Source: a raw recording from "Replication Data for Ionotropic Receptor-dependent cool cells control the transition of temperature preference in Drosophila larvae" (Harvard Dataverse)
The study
The authors ask how temperature sensing relates to the different temperatures preferred by early and late third-instar larvae, focusing on the dorsal organ cool cells (DOCCs), three sensory neurons per side, each with a dendrite bulb.

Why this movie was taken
It is one of 21 calcium recordings made to compare DOCC activity at 72 h and 120 h after egg laying under the same nominal temperature cycles. This is a live 120 h larva (late third instar), its head held in PBS between slide and coverslip. Ir21a-Gal4;UAS-GCaMP6m labels DOCCs; not all need be in view. Grey is GCaMP6m fluorescence (brighter = more calcium), plus background that is probably cuticle or tissue autofluorescence. Single panel; each frame is a maximum projection of a z-stack, lightly blurred, with fixed contrast and gamma 0.7. 0.298 µm/pixel; 87 frames, 2.44 s apart, 0 to 209.8 s. Nominal protocol: 26 °C for 30 s, then cooling towards 14 °C at 30-60, 90-120 and 150-180 s (about frames 13-26, 38-50, 63-75), each followed by 30 s of rewarming. The actual temperature trace is unknown and may be offset by several seconds. There is no motion correction, so movement and focus shifts can also change brightness.

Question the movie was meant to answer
Does DOCC fluorescence change during cooling and rewarming at this age, and if so when, how much, and similarly in each cycle?

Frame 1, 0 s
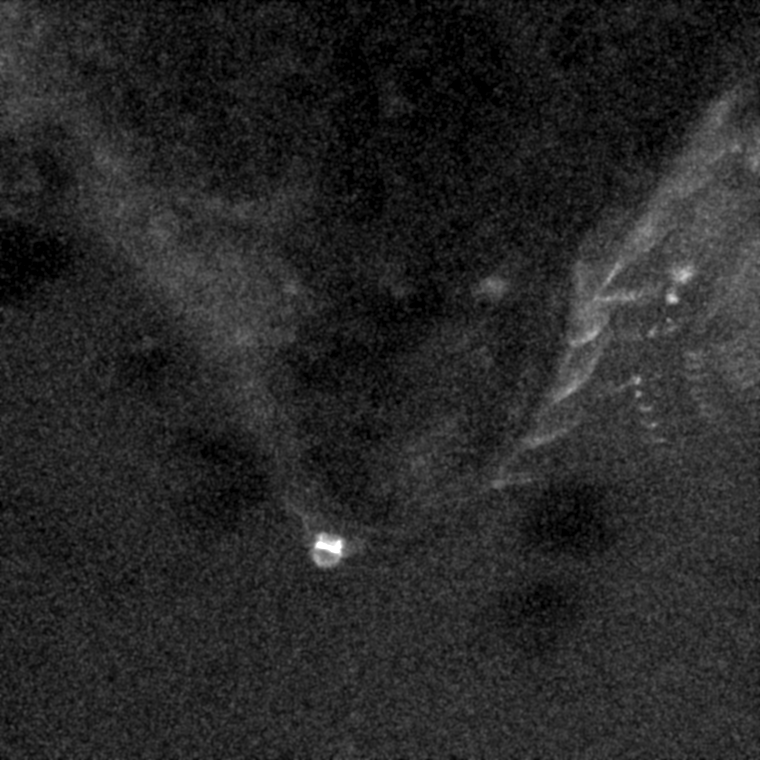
The dorsal organ cool cells (DOCCs) are paired sensory neurons at the larva's anterior tip, three per side. Each has a soma in the dorsal organ ganglion, a dendrite ending in a bulb, and an axon carrying temperature signals to the brain. From other work, cooling excites these cells through the ionotropic receptors Ir21a, Ir25a and Ir93a; depolarisation brings in calcium, while warming lowers their activity. They respond strongly to temperature change as well as to absolute temperature, so signal should rise as cooling proceeds and fall on rewarming. Larvae come to prefer cooler places late in the third instar, and this recording asks how DOCCs behave at that age over three nominal cooling cycles.

At the nominal 26 °C start, the DOCCs should be near rest, with little calcium bound to GCaMP6m. That fits the frame: no brightly lit cluster of neurons with dendrites is evident. A faint, soft patch inside the head could be a dim or defocused DOCC soma, but only a response to cooling would support that. The folded edge and rows of dots beside it are probably autofluorescent cuticle. The brightest object, compact, rounded and crossed by a bar, may be a cuticular sensory structure or labelled dendritic material; brightness alone does not show that it is active. One frame gives a starting level, not a response.

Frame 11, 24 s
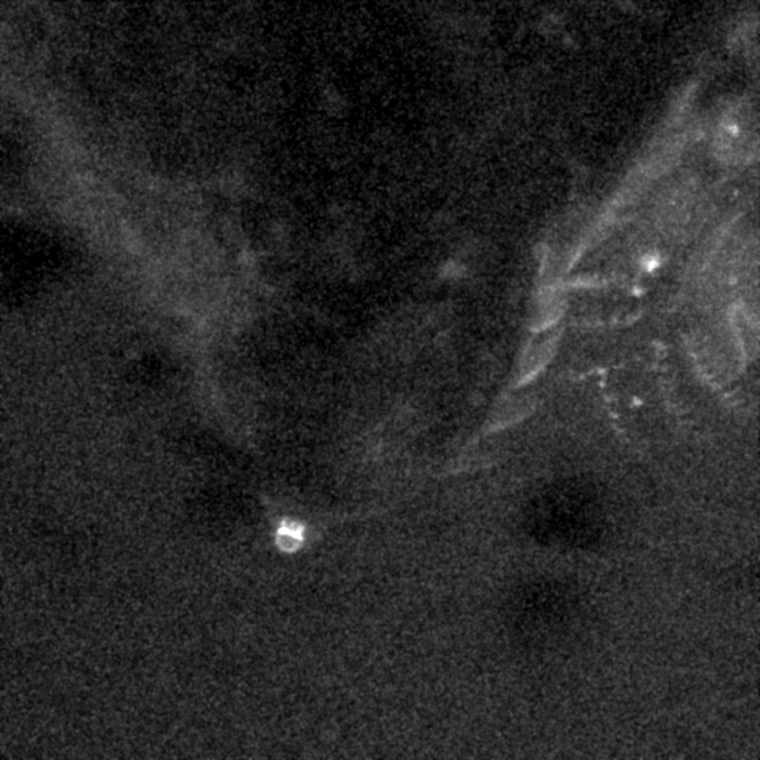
The DOCCs give no sign of a calcium rise in this interval, as expected for cool cells held near a steady, nominally warm temperature with little to open their cooling-gated channels. The possible soma inside the head stays soft-edged and sags slowly, losing roughly a fifth of its brightness, mostly by 10 s. A fall fits a cool cell that is still settling after some earlier cooling, though a small depth change could do the same. The patch keeps roughly the same position relative to the tip and folded edge, so it is part of the head, but that does not establish that it is a neuron.

What the larva does is move. Its tip edges forward until about 7 s, shifts sideways by 12 s, then draws back slightly by 24 s, probably from head and body-wall muscles working against the coverslip. This brings more rows of dots and ridges, probably cuticle, into view beside the folded edge, so their brightening need not mean calcium. The barred object at the tip stays bright throughout and shows a clearer rim at 24 s, more likely refocusing or tilt than activity. These frames supply a quiet baseline before the first nominal cooling.

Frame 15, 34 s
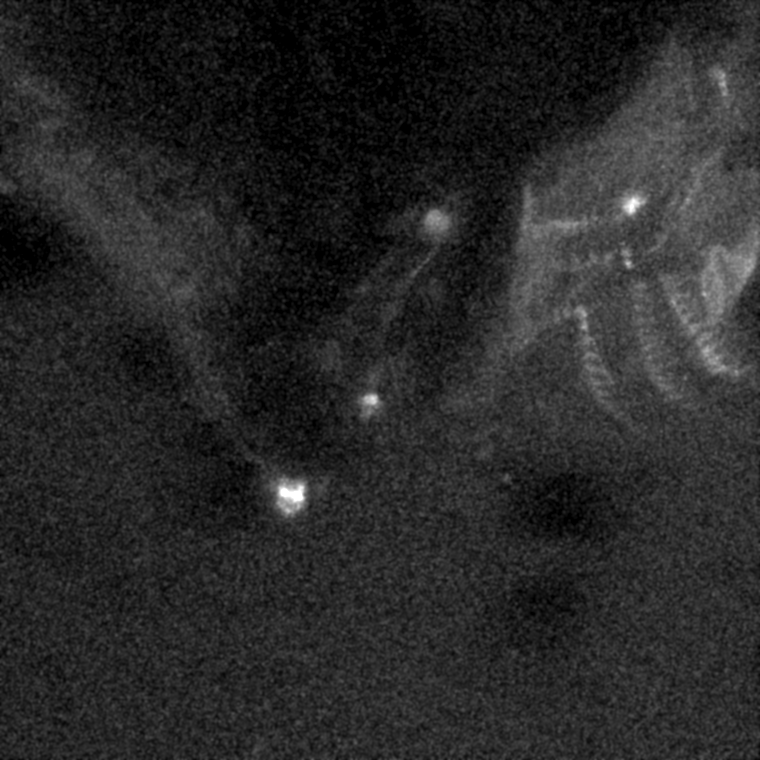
A DOCC is now visible as a whole sensory unit, and its calcium has probably jumped as cooling starts. The dim patch inside the head brightens by about two thirds at 29 s and reaches about two and a half times its resting brightness by 32 s, then holds. By 34 s it is a round soma with a thin process running toward the tip, ending near a compact bright spot first evident at 32 s. This layout fits a soma, dendrite and dendritic bulb, so the patch doubted earlier is very likely a neuron. Cold-gated current at the bulb would depolarise the cell, and calcium entry could then light both bulb and soma.

Movement is the main alternative. The head shifts and the cuticle refolds markedly between 32 and 34 s, so the sharper process partly reflects focus. However, the rise is already complete at 32 s, before that large shift and close to the nominal 30 s onset, which favours a real response. The barred tip object stays bright throughout, so it gives no clear cooling response.

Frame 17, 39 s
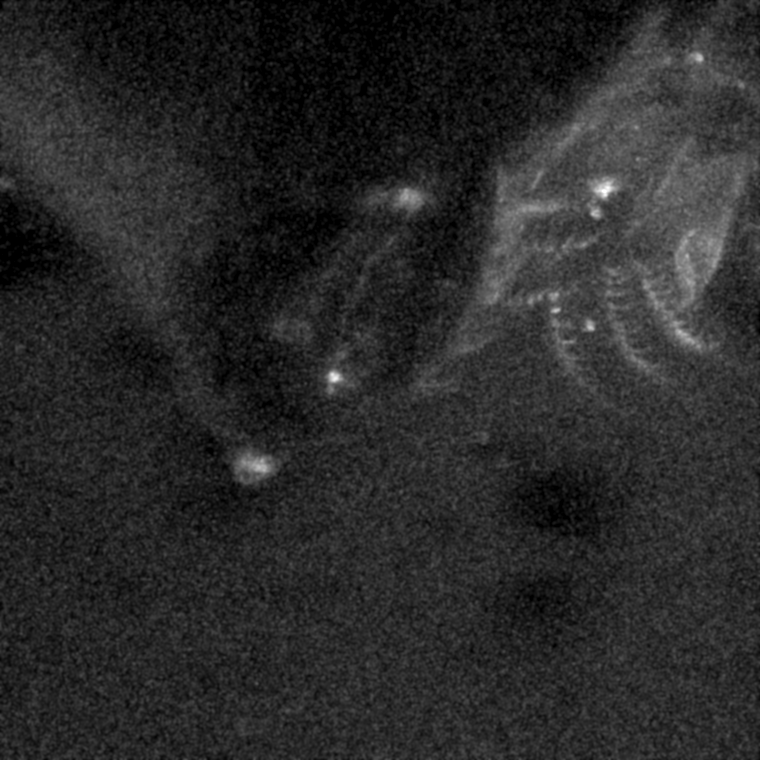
The visible DOCC keeps a raised signal as nominal cooling continues, but shows no clear further rise. Its soma stays well above the dim early baseline, softens a little at 37 s and is brighter again but elongated by 39 s. The spot at the far end of its process stays bright and compact, and moves with the soma, supporting its identity as the dendritic bulb of the same cell.

A second DOCC probably joins the response. A fainter patch beside the soma, just detectable at 34 s, is strongest at 37 s and still there at 39 s, partly merged with the brighter soma. Over the same frames a second track runs roughly parallel to the first dendrite toward another dim patch, which grows from 32 s. A soma, dendrite and bulb gaining signal together a few seconds after the first cell is what a neighbouring cool cell loading more weakly or later would give, although rotation into focus could add to it.

The whole head shifts together and the cuticle refolds. The barred tip object dims and changes shape, probably through tilt, so small differences between cells here cannot be read as calcium.

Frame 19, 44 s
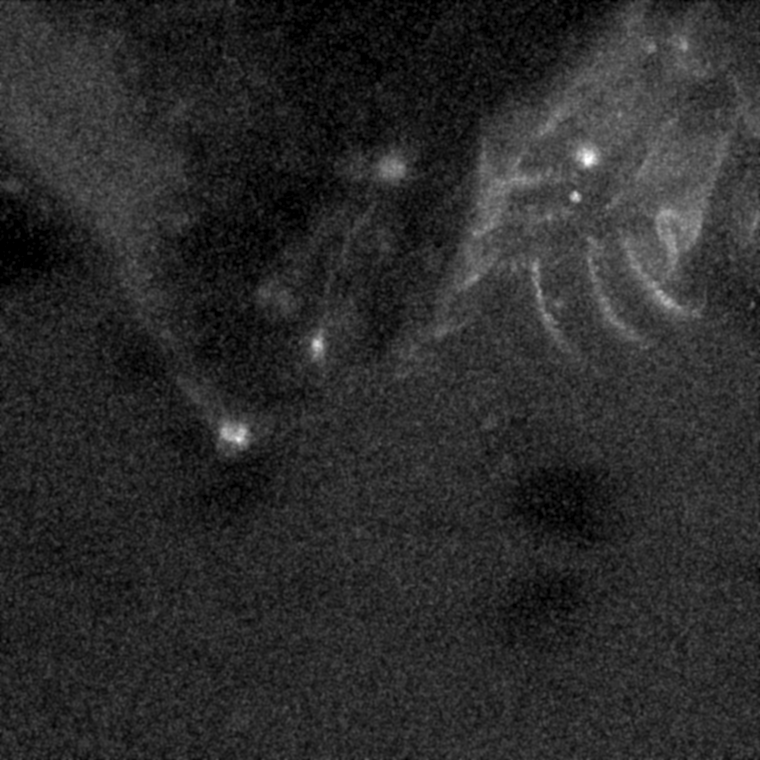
The visible DOCC stays calcium-loaded above its early baseline through the middle of the nominal cooling, but shows no further rise; if anything, its soma signal eases. The soma is compact at 41 s, then dimmer and softer by 44 s, while the dendritic bulb stays bright. Calcium entry may be levelling off as the cell adapts or as cooling slows, although defocus could soften the soma in the same way.

A second dendrite is now better supported: at 41 s two faint processes diverge from the soma region, one reaching the bright bulb and the other a dimmer, broad patch, probably a neighbouring DOCC's bulb. That track is harder to follow by 44 s, but the dim patch and the faint patch beside the soma both hold their raised level as the first soma eases. A second cool cell carrying its own, weaker response explains this better than glow from the first.

The head draws back almost as one piece by 41 s and then shifts sideways, with soma-to-bulb spacing unchanged. The barred tip object brightens again by 41 s, which supports tilt rather than calcium as the cause of its earlier dimming.

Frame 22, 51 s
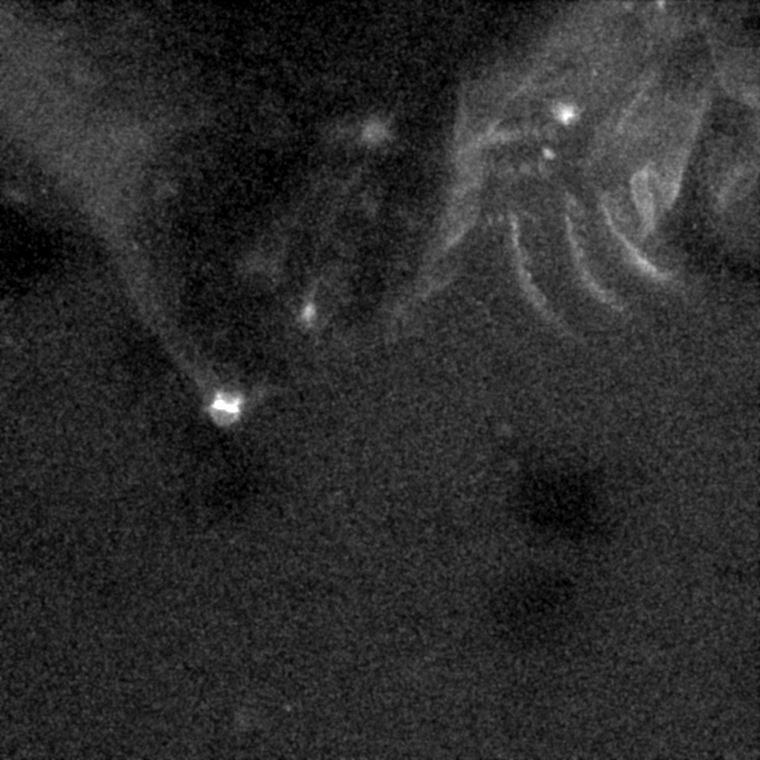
The visible DOCC's calcium signal is probably easing while nominal cooling still has several seconds to run. Its soma fades gradually from 44 to 51 s, though it remains visible above the surrounding tissue, and its dendritic bulb dims modestly too. This extends the levelling-off suspected earlier. Adaptation of the cool-gated current, with pumps and buffers clearing calcium, could produce it, as could a real temperature ramp that slows before the nominal end at 60 s.

The fade is not proof of adaptation, because the head draws back mostly between 44 and 46 s and its depth changes. The barred tip object brightens and regains its sharp bar while the neuron softens, which fits tilt bringing the tip into focus and the neuron out of it. Soma-to-bulb spacing hardly changes. The parallel track and dim patch of the possible second DOCC are still traceable at 46 s, then weaken, with no independent rise. The curved, finely toothed rows are probably oral ridges of cuticle.

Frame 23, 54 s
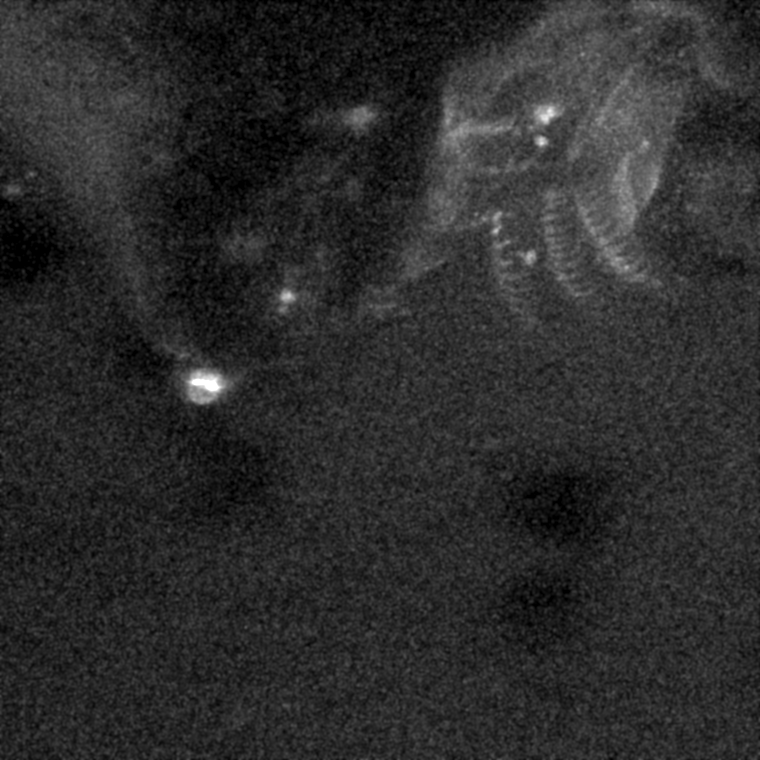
The visible DOCC keeps its calcium at about the reduced level reached by 51 s, with no new rise although nominal cooling should still be under way. Its soma is still faintly raised above the surrounding tissue, slightly broader and no brighter, and its dendritic bulb remains a compact bright spot. A plateau like this would fit calcium entry roughly balanced by clearance in a partly adapted cell, but a ramp that has already slowed would look the same.

The larva moves again. The head draws back and the oral ridges now resolve into separate teeth, so tilt or depth has changed. That probably explains why the process leading into the bulb fades. A small dim spot beside the bulb could be part of the same ending, since electron microscopy shows a swollen inner segment next to the lamellated bulb that makes the structure look divided (PMC12169854), but movement during the z-stack could also split one bulb in two. The faint patch beside the soma and the dim patch of the probable second DOCC also stay above their pre-cooling level, with no separate change.

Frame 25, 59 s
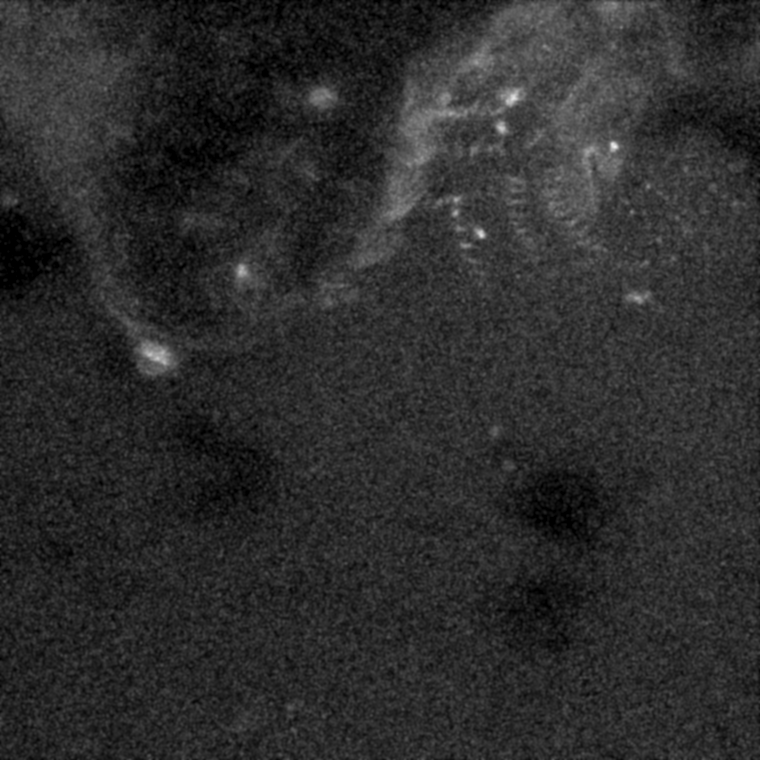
The visible DOCC keeps a modest calcium signal right up to the nominal end of cooling, with neither a late surge nor a clear fall in its soma. The soma holds its 54 s brightness and becomes rounder and more compact by 59 s, while its dendritic bulb dims by about a quarter. Partly adapted cold-gated current balanced by calcium clearance would explain this plateau, as would a ramp that has already flattened.

Head movement probably accounts for part of the difference. The head slides sideways and back across both steps with soma-to-bulb spacing almost unchanged. By 59 s the barred tip object loses much of its brightness and the oral ridges blur while the soma rounds up, so focus has probably shifted from the tip toward the soma. The extra spot beside the bulb does not persist as a separate point, so a motion-split bulb remains possible. The probable second DOCC's soma and bulb patches weaken but are still above their pre-cooling level. Rewarming should now test whether these signals are temperature-driven.

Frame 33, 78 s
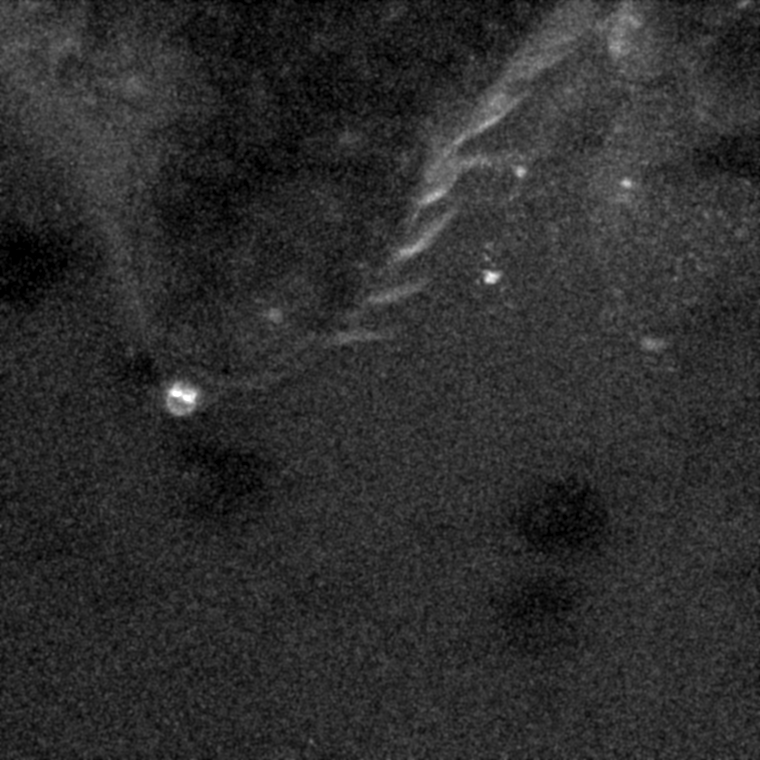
The visible DOCC loses most of its raised calcium signal during nominal rewarming, as a cool cell should when warming closes its cold-gated channels and pumps clear the remaining calcium. The fall is not immediate: the soma stays distinct through about 66 s, weakens slightly by 71 s, then is faint at 76 s and barely separable from tissue at 78 s. The dendritic bulb dims earlier, from about 66 s, and more clearly by 76 s. The probable second DOCC's soma and bulb patches sink over the same interval, so the loss is not confined to one cell. The lag could reflect slow calcium clearance and GCaMP6m decay, or a real temperature trace that trails the nominal one; DOCCs in sister recordings of the set also hold until about 70 s, which favours the shared temperature trace.

Focus is a rival for the later drop. Between 71 and 76 s the head pushes forward, and the barred tip object sharpens into a bright ring and bar just as the neuron fades. Soma-to-bulb spacing is unchanged, so the same cell is still being followed. The earlier, smaller decline precedes that push, which favours some real calcium loss. The next cooling will show whether the signal returns.

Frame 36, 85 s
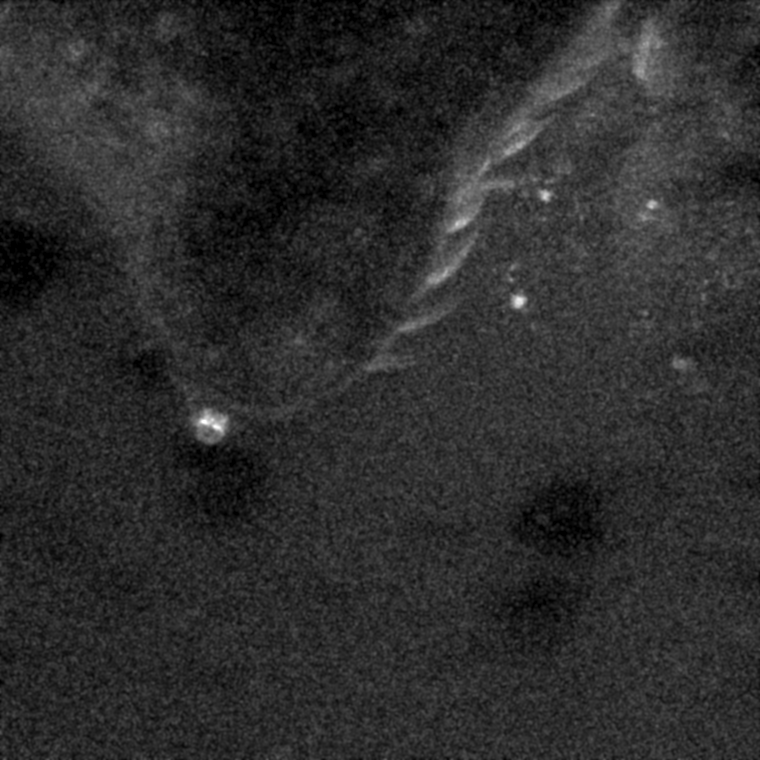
The visible DOCC is now close to its resting calcium level as nominal rewarming nears its end. Its soma is only a trace above the surrounding tissue through 85 s, and its dendritic bulb, still a compact spot at 78 s, becomes a weak, diffuse patch by 81 s and does not recover. Losing signal at both ends of the cell fits a cool cell whose cold-gated current has shut off while pumps clear the remaining calcium. The probable second DOCC's patches have faded as well. The soma is now well under half as bright as at the start of the recording, a step down that sister recordings share, so the first nominal 26 °C period was probably not the cell's lowest calcium.

The bulb's drop within one frame could also be a focus change. The head keeps advancing and slides sideways almost as one piece, while the head's outline next to the tip becomes easier to trace. The barred tip object stays bright, though slightly less crisp by 85 s, so the tip has not left focus, but the neuron may lie at another depth. This low level is the starting point for the second nominal cooling, due at about 90 s.

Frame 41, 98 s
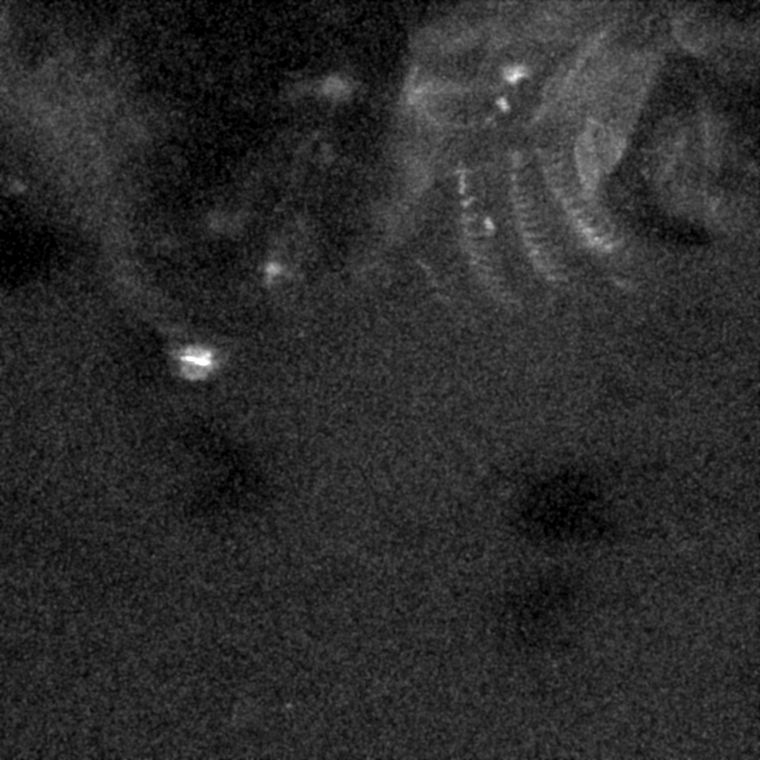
The visible DOCC probably begins a second calcium response as the second nominal cooling starts, which is what reopening cold-gated channels should produce. Its soma is barely above tissue through 90 s, then reappears distinctly at 93 s and stays raised. Its dendritic bulb strengthens a little at 93 s from a diffuse patch and is compact by 95 s. Both remain raised at 98 s with roughly their earlier spacing, so this is very likely the same cell. The delay from nominal onset is about 3 s or less; a signal that rises, falls and returns on schedule favours temperature over chance refocusing.

The probable second DOCC responds again too. Its broad bulb patch climbs from 93 s, and the faint patch beside the first soma returns at 95 to 98 s, one or two frames behind the first cell, as in cycle one. In other work the B-type DOCC takes longer to activate on cooling than the two A-type cells (PMC11459462), so this could be a B-type cell, but that is a guess.

Focus still contributes: the oral ridges come into view as the neuron brightens, and the head retracts sharply between 95 and 98 s. However, the soma reappears before that retraction, while the barred tip object stays bright throughout.

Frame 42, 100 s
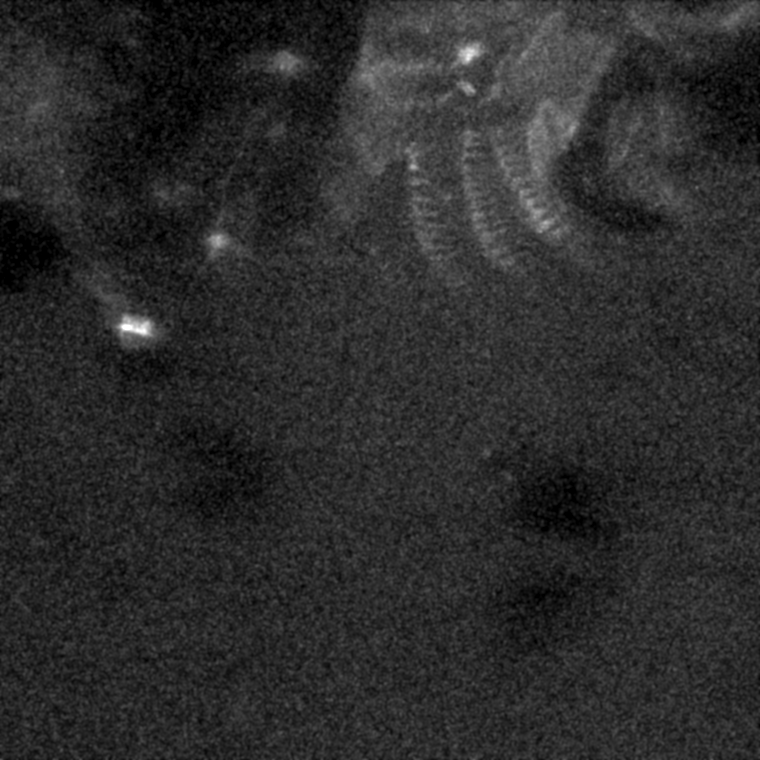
The visible DOCC holds its raised calcium into the second nominal cooling, and its dendritic bulb gains further. Its soma is about as bright as just before the head's retraction, while the bulb is clearly brighter than at 98 s, by roughly half. Part of that gain is the end of motion blur, but continued cold-gated entry at the sensory ending would also add to it.

A thin dendrite can now be followed from the bulb most of the way toward the soma, and its line points at the soma. This strengthens the view that both belong to one neuron. The dendrite probably emerged because the head moved into a better plane, rather than from a calcium wave along it.

The head shifts sideways and back, with soma-to-bulb spacing almost unchanged. The barred tip object loses some of its rounded rim while keeping its bar, which fits a small tilt. The probable second DOCC keeps its signal: its dim bulb patch travels along and stays as raised as at 98 s, though it looks broken up, perhaps because the lamellated bulb and the swollen segment next to it form two lobes (PMC12169854).

